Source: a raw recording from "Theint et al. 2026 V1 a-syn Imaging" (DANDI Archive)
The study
Lewy body dementias involve alpha-synuclein aggregates in cortical neurons and impaired visual perception. The authors injected primary visual cortex (V1) of Thy1-jRGECO1a mice with alpha-synuclein pre-formed fibrils, which seed aggregates, or a control solution, and imaged awake mice through a cranial window over the following months.

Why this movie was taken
It is one of many recordings made to compare spontaneous and visually evoked activity. Awake, head-fixed mouse 329, V1, 70 µm deep, 4 months after injection; the file does not say which injection. jRGECO1a (red calcium indicator, shown in gray) brightens when neurons and their processes fire; it does not report aggregates. Left: fluorescence. Right: rise above each pixel's 30th percentile (dF/F, black 0%, white +71%), smoothed; faint flickering grain is photon noise. By protocol, gratings in one of 8 directions drifted for 1 s, with 3 s gray between; onsets and directions are not in the file. Excerpt of raw frames 553-1152 of 1500, recorded at 10 Hz, 4 averaged per frame (0.4 s); 0 to 59.6 s; 1.1 µm pixels. Rigidly aligned; motion in depth and bleaching uncorrected. Not selected for content; may be uneventful.

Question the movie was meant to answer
Which neurons or processes, if any, change in calcium signal while gratings are shown, when, and where in the field?

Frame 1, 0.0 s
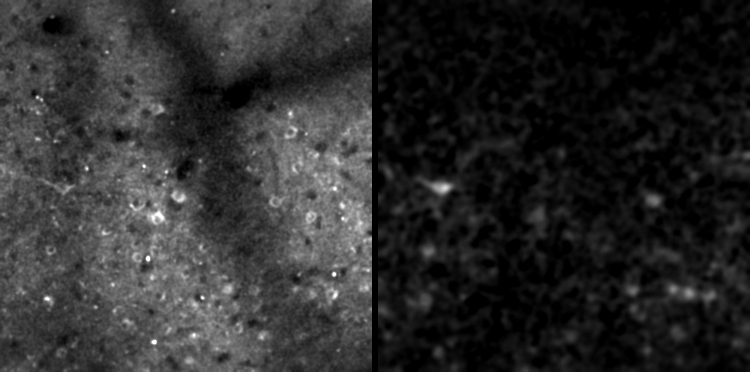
This is the top of mouse V1, around the border of layers 1 and 2, where superficial neurons sit among dendrites and axons. Thy1 drives jRGECO1a mainly in excitatory neurons. Spikes open voltage-gated calcium channels, and the indicator brightens quickly and then fades with a reported half-decay of only 0.11-0.18 s in V1 neurons of these mice [PMC6181368], so spikes within one 0.4 s frame blur together but a burst can vanish in a frame or two. Several somata appear as rings because the indicator fills the cytoplasm and largely spares the nucleus. The haze between them is neuropil, and the compact bright specks are probably processes cut across or indicator accumulated in lysosomes, as known for jRGECO1a [PMC4846379]. The broad dark branching band is probably the shadow of overlying pial vessels, which dims the tissue beneath it and makes its activity noisier, though not invisible.

V1 neurons typically prefer particular grating orientations or directions, so each grating should recruit only some of them. The experiment asks whether fibril-seeded alpha-synuclein aggregation alters that recruitment or spontaneous firing.

At this moment the network is sparsely active. One triangular neuron and its tapering process are clearly elevated, consistent with recent firing that raised calcium in soma and dendrite together. A few weaker spots are raised, including a short row beyond the vessel shadow that could be one dendrite or several cells. The brightest ring-shaped somata show little rise, so their brightness reflects baseline fluorescence. Without stimulus times, this activity cannot be called visual or spontaneous.

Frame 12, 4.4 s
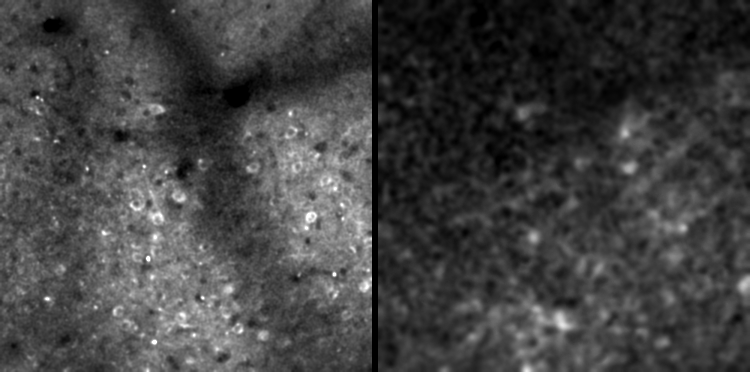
A scattered group of V1 neurons fires nearly together, then falls quiet, and a more diffuse activation follows. At 0.8 s roughly ten somata brighten strongly, mostly in the part of the field below the vessel fork and on both sides of its shadow, while the neuropil between them rises by about 15%. By 1.6 s most of the rise is gone, so this was probably a brief spike burst whose calcium was quickly cleared. After a lull, a small cluster near the lower edge rises again at 3.2-3.6 s, including two members of the first group. By 4.4 s the neuropil dominates, rising by about 15-25% below and to the right of the fork but only about 4% at the upper left, which suggests broad input to dendrites and axons with few somata firing strongly. Vessels, nuclei and bright specks keep the same pattern, so movement in depth is an unlikely cause.

The roughly 3-4 s spacing is compatible with the 4 s grating cycle, but two episodes cannot separate vision from arousal or spontaneous activity.

The triangular neuron fades within 0.8 s and brightens again faintly at 4.0 s in the same place. It probably fires in short bursts and is simply too dim at rest to be seen between them.

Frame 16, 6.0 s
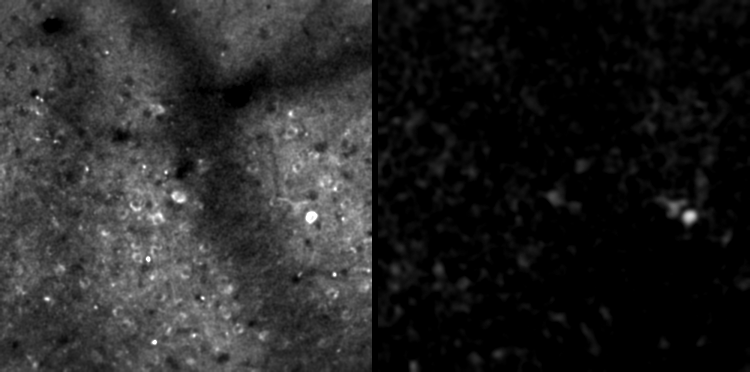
Firing passes from the diffuse neuropil rise to a few separate neurons, active one after another rather than as a group. At 4.8 s one soma to the right of the vessel shadow and another near the lower edge brighten strongly, then largely fade within 0.4-0.8 s, consistent with brief bursts. At 5.2 s a pair far to the left and a ring-shaped cell bordering the shadow rise instead.

The bright ring-shaped soma to the right of the shadow behaves differently: it is modestly raised at 4.8 and 5.2 s, then strongly at 5.6 and 6.0 s, when its dark centre fills in. Calcium is probably accumulating through repeated spiking. This staggered order could reflect different inputs or preferences, but does not identify a stimulus.

At 6.0 s the neuropil signal drops almost everywhere, by about a tenth of baseline in one 0.4 s step, which this fast indicator allows when shared input stops. A thin branching process beside the active soma brightens while its surroundings darken, so it is probably a dendrite of another neuron carrying its own calcium rise. Vessels, nuclei and specks do not change with the drop, so a shift in depth is not needed to explain it.

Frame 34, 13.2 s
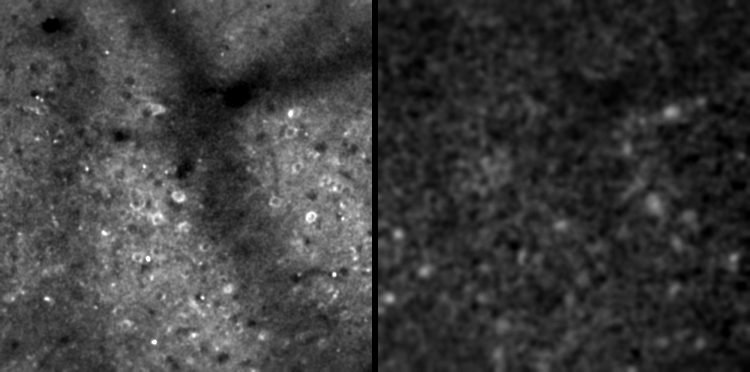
The repeatedly firing neuron slowly quietens: its soma stays weakly raised until 7.6 s and is a dark-centred ring again by 8.4 s. Around it, firing is sparse and brief. At 6.4 s three other somata, one at the lower left and two at the lower right, brighten together although the neuropil is at its lowest, a small shared burst that one lower-right cell carries into 6.8 s. One soma at the lower left follows at 7.2 s, when the branching process beside the quietening neuron flashes again, and another near the lower edge at 9.6 s. At 10.4 s a soma left of the vessel shadow and one near the lower edge fire with almost no neuropil rise, and at 10.8 s a scattered, weaker group brightens over a modest one. It is largely gone by 11.2-12.0 s, which fits a brief shared drive. Coming about 10 s after the first group, it does not fit a simple 4 s rhythm, though different directions could recruit different cells.

The neuropil then builds from 12.0 s to about 13% above baseline at 13.2 s, nearly field-wide. Tissue beneath the shadow shares it, as expected, because the shadow dims resting and active signal alike. A soma right of the shadow leads at 12.4 s, and the ring-shaped soma at the shadow's edge brightens with it and decays through 13.2 s, so both probably fired. This looks like widespread synaptic input with a few cells spiking.

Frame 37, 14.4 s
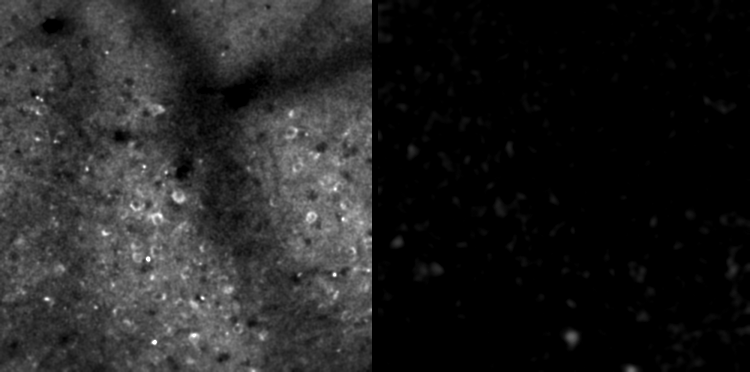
Once the diffuse rise passes its peak, a few neurons on the left fire together in a short burst. At 13.6 s a soma nearer the shadow is briefly and strongly raised. At 14.0 s a far-left soma, an adjacent elongated patch (perhaps two touching cells or a soma with its process) and a spot left of the vessel shadow brighten, and a soma near the lower edge brightens most. That last soma was already rising at 13.6 s and still stands clear of its surroundings at 14.4 s, the best evidence here for spiking with calcium still clearing. The spot left of the shadow and this lower-edge soma are the two that fired together at 10.4 s, so the pairing repeats after 3.6 s. Recruitment is otherwise staggered.

At 14.4 s the neuropil signal falls almost everywhere in one 0.4 s step, beneath the vessel shadow too, and the bright ring-shaped somata to its right dim. Vessels, nuclei and specks are unchanged and the indicator is fast enough, so this is most simply the end of the shared input that began at 12.0 s. The ring-shaped soma at the shadow's edge has faded by 13.6 s, completing a decay that fits a single burst. The interval between the paired bursts is close to the grating cycle, but one repeat does not tie it to a grating.

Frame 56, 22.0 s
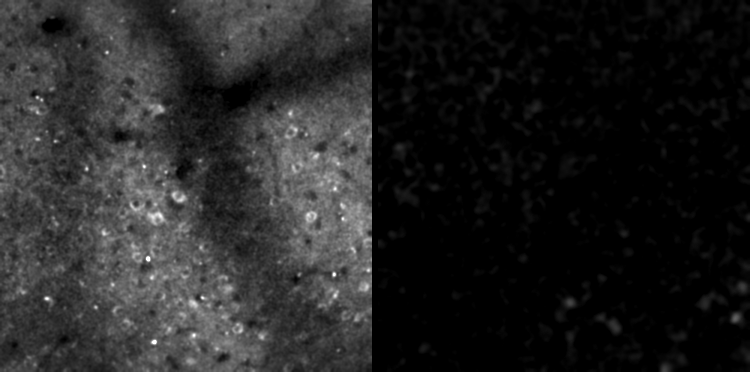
Firing falls to almost nothing at 15.2-16.0 s, then restarts as sparse activity in which different neurons take turns. At 17.2 s a soma near the lower edge brightens strongly. At 17.6 s a far-left soma and a second left-hand soma take over, on top of a diffuse rise of about 10%; the far-left cell stays strongly raised at 18.0 s and weakly at 18.4 s, probably through continued spiking. The lower-edge soma from the last burst is raised at 18.0-18.4 s. At 19.2 s a lower-right soma roughly doubles its fluorescence, and a second one joins at 19.6 s as the first fades.

A ring-shaped neuron left of the vessel shadow fires twice, filling in at 20.0 s, dimming at 20.4 s and filling in again at 20.8 s. Thin processes stand out around it while the neighbouring ring barely changes, so spikes probably back-propagated into its dendrites. A spot right of the shadow is raised too. At 21.2 s a cell at the left border flashes strongly for one frame. By 22.0 s these neurons are dim again and only weak lower-right spots remain.

The lower-edge soma's bursts at 10.4, 14.0 and 18.0 s are spaced by about 4 s, which fits the grating cycle, but its weaker rise at 20.8 s does not, so visual drive remains unproven.

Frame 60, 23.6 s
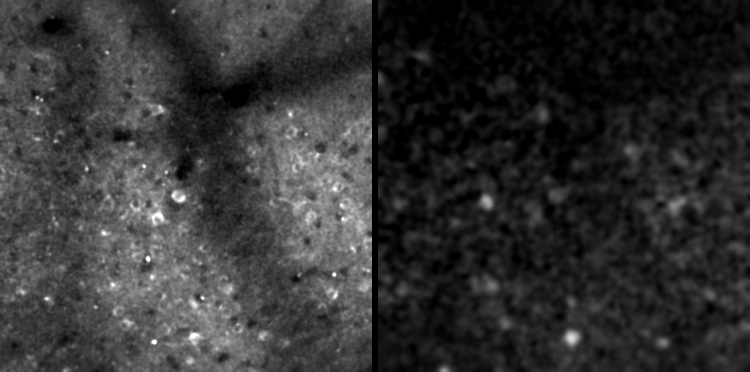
A scattered group of V1 neurons becomes active in sequence. A few cells near the lower edge start at 22.4 s. At 22.8 s a soma left of the vessel shadow and a far-left cluster join. The ring-shaped soma beside the shadow that fired at 20.0 and 20.8 s is only starting to rise then, and peaks at 23.2 s with a faint extension, perhaps calcium in a dendrite. A neighbour further left also rises at 23.2 s and stays raised at 23.6 s. The lower-edge soma peaks, dips, then rises again, consistent with two separate bursts.

The lower-edge soma's 22.4 s onset extends a run of bursts at about 10.4, 14.0, 18.0 and 22.4 s, modestly strengthening a possible link to the gratings. Its extra rises at 20.8 and 23.6 s still argue against visual drive alone. The soma left of the shadow shared three of those bursts, at 10.4, 14.0 and 22.8 s, so the two may receive common input.

Most of the other cells lose their signal by 23.6 s. With an indicator this fast, that is what brief bursts ending one after another should look like, while the diffuse signal holds at roughly 9%, suggesting that input continues.

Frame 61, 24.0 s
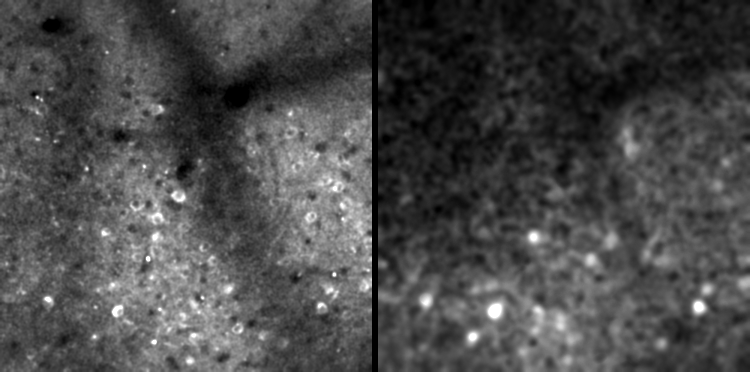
A different set of V1 neurons now becomes active. Within one 0.4 s step, about six somata brighten strongly, mostly below and left of the vessel shadow with one at the lower right, while the neuropil around them rises by about 20-25%, against about 7% at the upper left. Several of these cells probably fired a near-synchronous burst on top of strong shared input to this part of the field. The strongest, at the lower left, was only a faint ring at 23.6 s. A small soma just below the ring-shaped neurons left of the shadow appears where none was clear before, probably because it is dim at rest and has just fired.

The vessel profile at the fork looks crisper only because the tissue around it is brighter: its dark area is not larger, and nuclei and specks keep their places. The switch of active cells is therefore mostly a switch in firing. The lower-edge soma and its far-left counterpart lose nearly all their rise in the same step, which the reported half-decay of 0.11-0.18 s permits [PMC6181368]. Without onsets, a grating response cannot be assigned.

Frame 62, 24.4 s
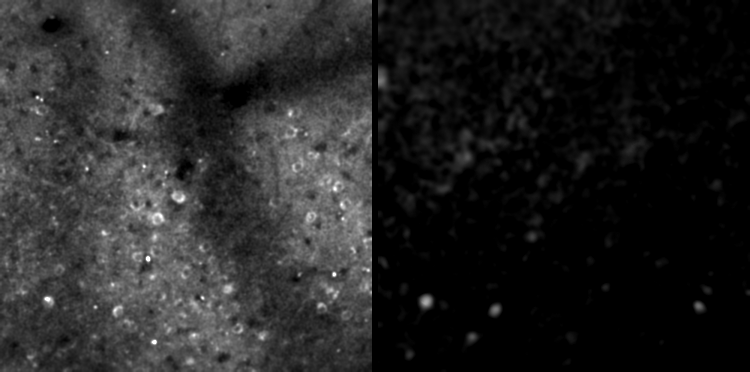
Three or four of the neurons that lit up at 24.0 s still hold calcium, which makes them the best candidates for a strong shared burst. The lower-left soma that was strongest has dropped by roughly half, while its neighbour further left keeps its full rise and now leads, probably because it went on spiking. The lower-right soma and a cell just below the lower-left pair also stay raised. All four stand out although the neuropil around them has fallen to baseline or below, so a general brightening cannot explain them.

The soma left of the vessel shadow has nearly vanished, so it probably fired only briefly.

The diffuse signal collapses from about 20% to baseline in this one step. Specks, nuclei and vessels show no matching change, so a loss of focus or of illumination is unlikely, and two to four indicator half-lives fit into 0.4 s. The neuropil probably lost its shared input abruptly, while a few somata kept enough calcium to outlast it. Why the neuropil falls slightly further than the somata is not shown; smaller, briefer rises in thin processes would be one reason.

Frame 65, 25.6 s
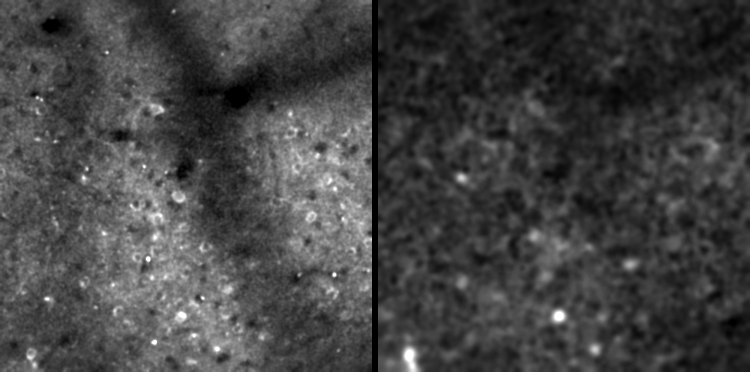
The shared burst ends, and within a second different V1 neurons take over. By 24.8 s the four candidate somata have lost nearly all their rise, as expected once spiking stops and calcium is cleared. A soma near the lower edge begins to rise at 25.2 s and becomes strongly raised by 25.6 s, probably through continued spiking. At 25.6 s a cell in the lower-left corner also brightens together with an attached process, which may be calcium spreading through soma and dendrite. The same corner patch had brightened with the group at 0.8 s.

The neuropil rises broadly at the same time, to roughly 16% above baseline, and again the fixed pattern of vessels, nuclei and specks does not change. This is probably widespread synaptic input rather than a depth shift, and it is more evenly spread over the field than the rise at 24.0 s, which favoured the lower part.

The 24.0 s somata do not brighten again during this second diffuse rise, although the neuropil around them does. They therefore follow something more selective than the general input, as expected for neurons with individual stimulus or network preferences. Nothing here identifies a grating.

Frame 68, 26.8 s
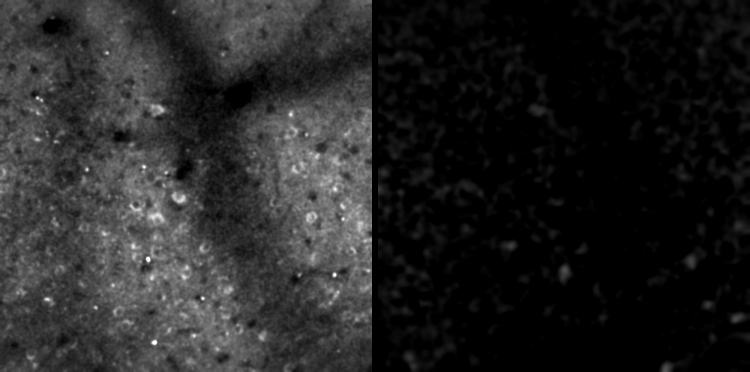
Firing again passes between individual V1 neurons, with no group burst. The lower-left corner soma stays strongly raised at 26.0 s after its attached process has disappeared, then drops by more than half at 26.4 s, a gradual course that fits a burst being cleared. A lower-right soma with a thin straight process rises at 26.0 s and stays up at 26.4 s, when a second lower-right soma near the vessel shadow brightens strongly and one far to the left joins them. The straight process brightens with its soma, which suggests calcium in a dendrite.

The lower-edge soma that led at 25.6 s loses its entire rise in one 0.4 s step, so its spiking must have stopped almost at once, whereas the corner cell was probably still firing at 26.0 s.

At 26.8 s the diffuse signal falls from about 12% to baseline across the field, beneath the vessel shadow included, and nearly all the active somata fade with it. The tissue pattern does not change, and the indicator clears fast enough, so the network has probably gone briefly quiet together, as it did after the rises at 14.0 and 24.0 s. No grating response can be assigned.

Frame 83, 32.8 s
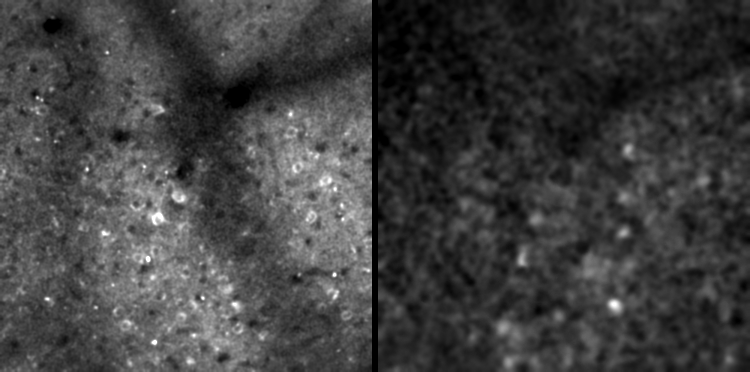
V1 fires only one or two cells at a time for about 5 s before a broader activation. A lower-right soma is strongly raised at 27.2-27.6 s, two somata near the lower edge and one at the lower right at 28.0 s, and a weaker lower-right spot at 28.8 s; little stands out at 29.6 s. At 30.0 s a few scattered cells rise weakly to moderately. At 30.8-31.2 s a small neuron left of the vessel shadow brightens with short processes. It lies just beside the ring-shaped neurons there and is a different cell from the one that fired at 20.8 s. A lower-left soma fires at 31.2 s.

At 32.0 s two left-hand somata are strongly raised, one of them building since 31.6 s, and a third near the lower edge more weakly, while much of the field sits at baseline. That contrast makes them good candidates for spiking. One of the pair still holds calcium at 32.4 s, when the neuropil begins to rise and several cells on both sides of the shadow join. By 32.8 s all three early cells are quiet, another lower-edge soma leads, and the neuropil stands about 15% above baseline. The tissue pattern is unchanged, so the neuropil rise probably reflects real shared input that recruits new cells while the earlier ones fall silent. No grating response can be assigned.

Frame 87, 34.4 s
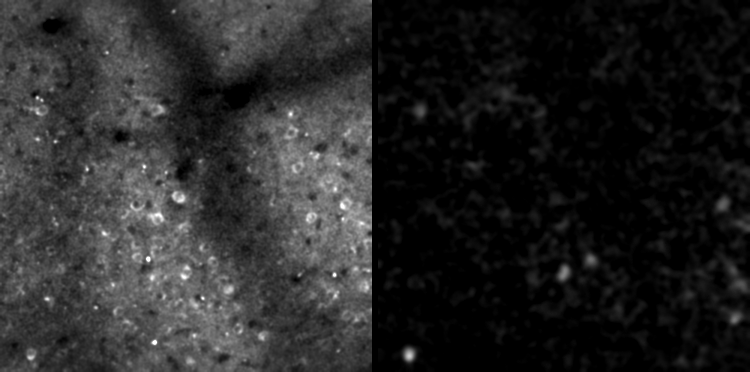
Activity passes through a local cluster of V1 neurons left of the vessel shadow while the neuropil stays raised. The lower-edge soma that led at 32.8 s has largely faded by 33.2 s, when one of the bright ring-shaped somata fills in and a smaller neighbour, the cell that flashed at 30.8-31.2 s, brightens beside it. The ring weakens at 33.6 s while the neighbour stays fully raised, so the neighbour probably spiked for longer. A soma, or two touching cells, further down then rises sharply at 34.0 s, together with the lower-left corner cell.

The last two stay raised at 34.4 s while their surroundings fall to baseline, the corner cell even stronger than before, making them the best candidates for continuing bursts. The corner cell is probably the one active near 26 s. The neuropil rise, which had lasted from 32.4 to 34.0 s, ends in a single 0.4 s step without any change in vessels, nuclei or specks, so a shared input probably stopped. It lasted longer than one 1 s grating, which suggests that it was not a simple response to a single stimulus. The staggering of cells within it could reflect local recurrent excitation or different inputs; no grating response can be assigned.

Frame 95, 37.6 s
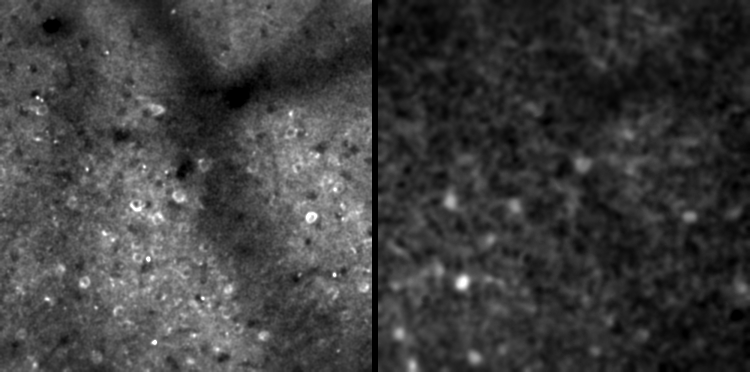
V1 goes nearly quiet, fires one sharp sparse burst, then shifts to a broader activation. The corner cell and the lower cluster have mostly faded by 34.8 s, ending their bursts. At 36.0 s the soma beside the corner cell more than doubles its fluorescence, the largest rise so far, and the lower-edge soma of the earlier repeated bursts brightens strongly too, joined by a far-left soma and an elongated cell right of the vessel shadow. The two leading somata remain raised at 36.4 s although the field has dropped to baseline, so a shared burst with calcium still clearing is likely. At 36.4 s the triangular neuron seen at the start brightens again, soma and tapering processes together, for a single frame. Its reappearance in the same place supports a real burst that spread into its dendrites.

By 37.2 s those cells are quiet and the neuropil rises. A ring-shaped soma right of the shadow is modestly raised. At 37.6 s a lower-left soma leads, with thin processes standing out nearby, and several left-hand cells join over a neuropil rise of about 13%. The tissue pattern is stable, so the rise is probably shared input to many dendrites and axons. No grating response can be assigned.

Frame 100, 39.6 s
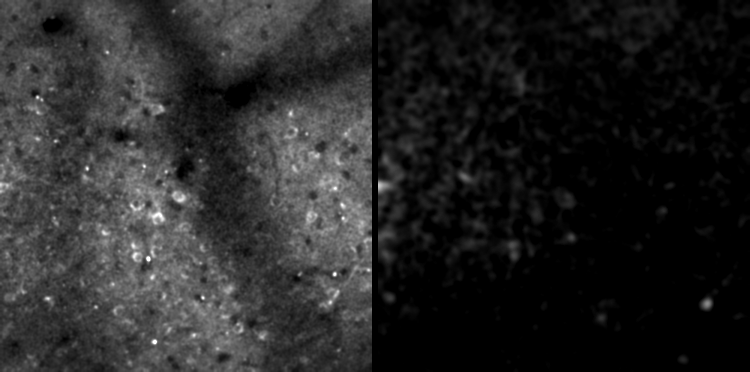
A local group of V1 neurons fires together over one of the two largest neuropil rises of the recording so far. The 37.6 s leader has lost its rise by 38.0 s, a brief burst quickly cleared. At 38.4 s one of the bright ring-shaped somata beside the vessel shadow, a cell to the right and neighbours near the lower edge start to rise. By 38.8 s a tight lower-edge cluster and a lower-right soma are strongly raised, while the neuropil brightens by about 20-25% below and right of the fork but only about 6% at the upper left. A regional pattern of this kind points to input reaching this part of V1, with some of its neurons brought to threshold.

The cluster is mostly faded at 39.2 s, when one left-hand soma fires alone and a lower-right soma stands out with a straight process. The same soma and process brightened together at 26.4 s and are faintly visible at rest, so this is probably calcium in a soma and its dendrite, still clearing at 39.6 s. The ring stays weakly raised, consistent with lingering calcium. The neuropil falls by about 14% of baseline in one step and then further, with no comparable change in the underlying structure, so the shared input has probably ended. No grating response can be assigned.

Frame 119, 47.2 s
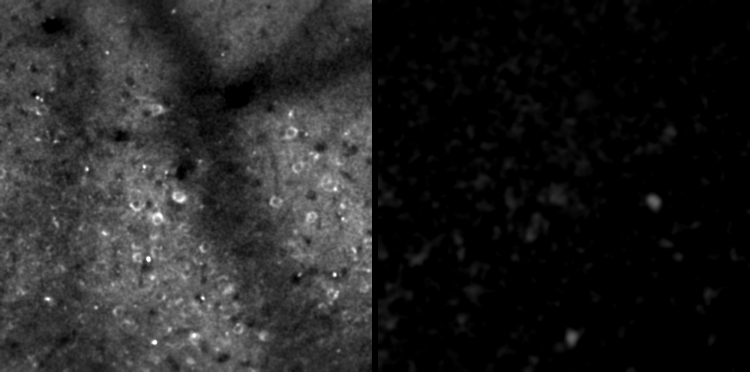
V1 moves from isolated firing to a scattered group burst, then back to single cells. A lower-left soma jumps at 40.4 s and stays strongly raised until 41.2 s, longer than clearance would take, so it probably kept spiking. At 42.0 s a soma left of the vessel shadow, a different lower-left soma and one at the lower right brighten strongly with several weaker cells. The last two also led the burst at 24.0 s, so this pairing recurs and may reflect shared tuning or connections. The neuropil rise is stronger below the fork than above it, suggesting shared synaptic input. Another left-hand soma peaks at 42.4 s, and the corner patch, with what may be an attached process as at 25.6 s, is strongly raised from 42.8 to 43.6 s while most other cells go quiet.

The lower-left soma of 42.0 s fires again at 44.0 s. A soma beneath the vessel shadow is raised at 45.2-45.6 s, and the lower-right soma returns at 45.6 s and fades over 0.8 s, with a weaker ring-shaped soma left of the shadow at 46.0-46.4 s. That 3.6 s spacing is close to the grating cycle, but one repeat does not establish visual drive.

The ring-shaped soma at the shadow's edge brightens at 46.8 s and decays at 47.2 s, as at 5.2 and 12.4 s, which fits a brief burst. A lower-edge soma is weakly raised at 47.2 s.

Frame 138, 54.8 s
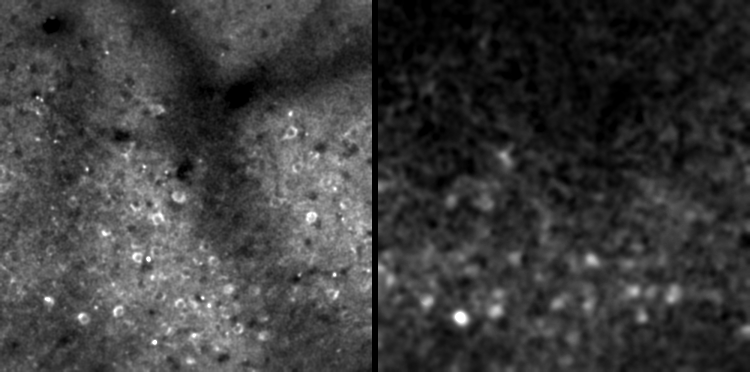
V1 fires as a series of small, changing sets of neurons, then as a larger scattered group. At 48.4 s a lower-left soma and one bordering the vessel shadow are strongly raised. At 49.2 s the lower-right soma that fired at 45.6 s is strong again, a second 3.6 s interval. By 49.6 s one of the bright ring-shaped somata left of the shadow has filled in, with short extensions that may be dendritic calcium, and a neighbour joins it; both are rings at baseline by 51.2 s, when almost nothing is active. A lower-right soma fires alone at 51.6 s.

Two lower-edge somata are raised at 52.4 s, and the stronger holds through 52.8 s. At 53.2 s a ring-shaped soma right of the shadow and a neighbour brighten, and by 53.6 s the ring has filled in completely while its surroundings stay low, so strong spiking is likely; by 54.8 s it is a dark-centred ring again, its calcium mostly cleared. A soma beneath the shadow also fires at 53.6 s.

At 54.8 s roughly ten somata, mostly in the lower half, brighten together over a neuropil rise that is weaker above the fork, suggesting shared input. The strongest, at the lower left, roughly doubles its fluorescence. It is the cell that fired at 32.0 s and is almost invisible at rest, which explains why no ring was seen there just before. No grating response can be assigned.

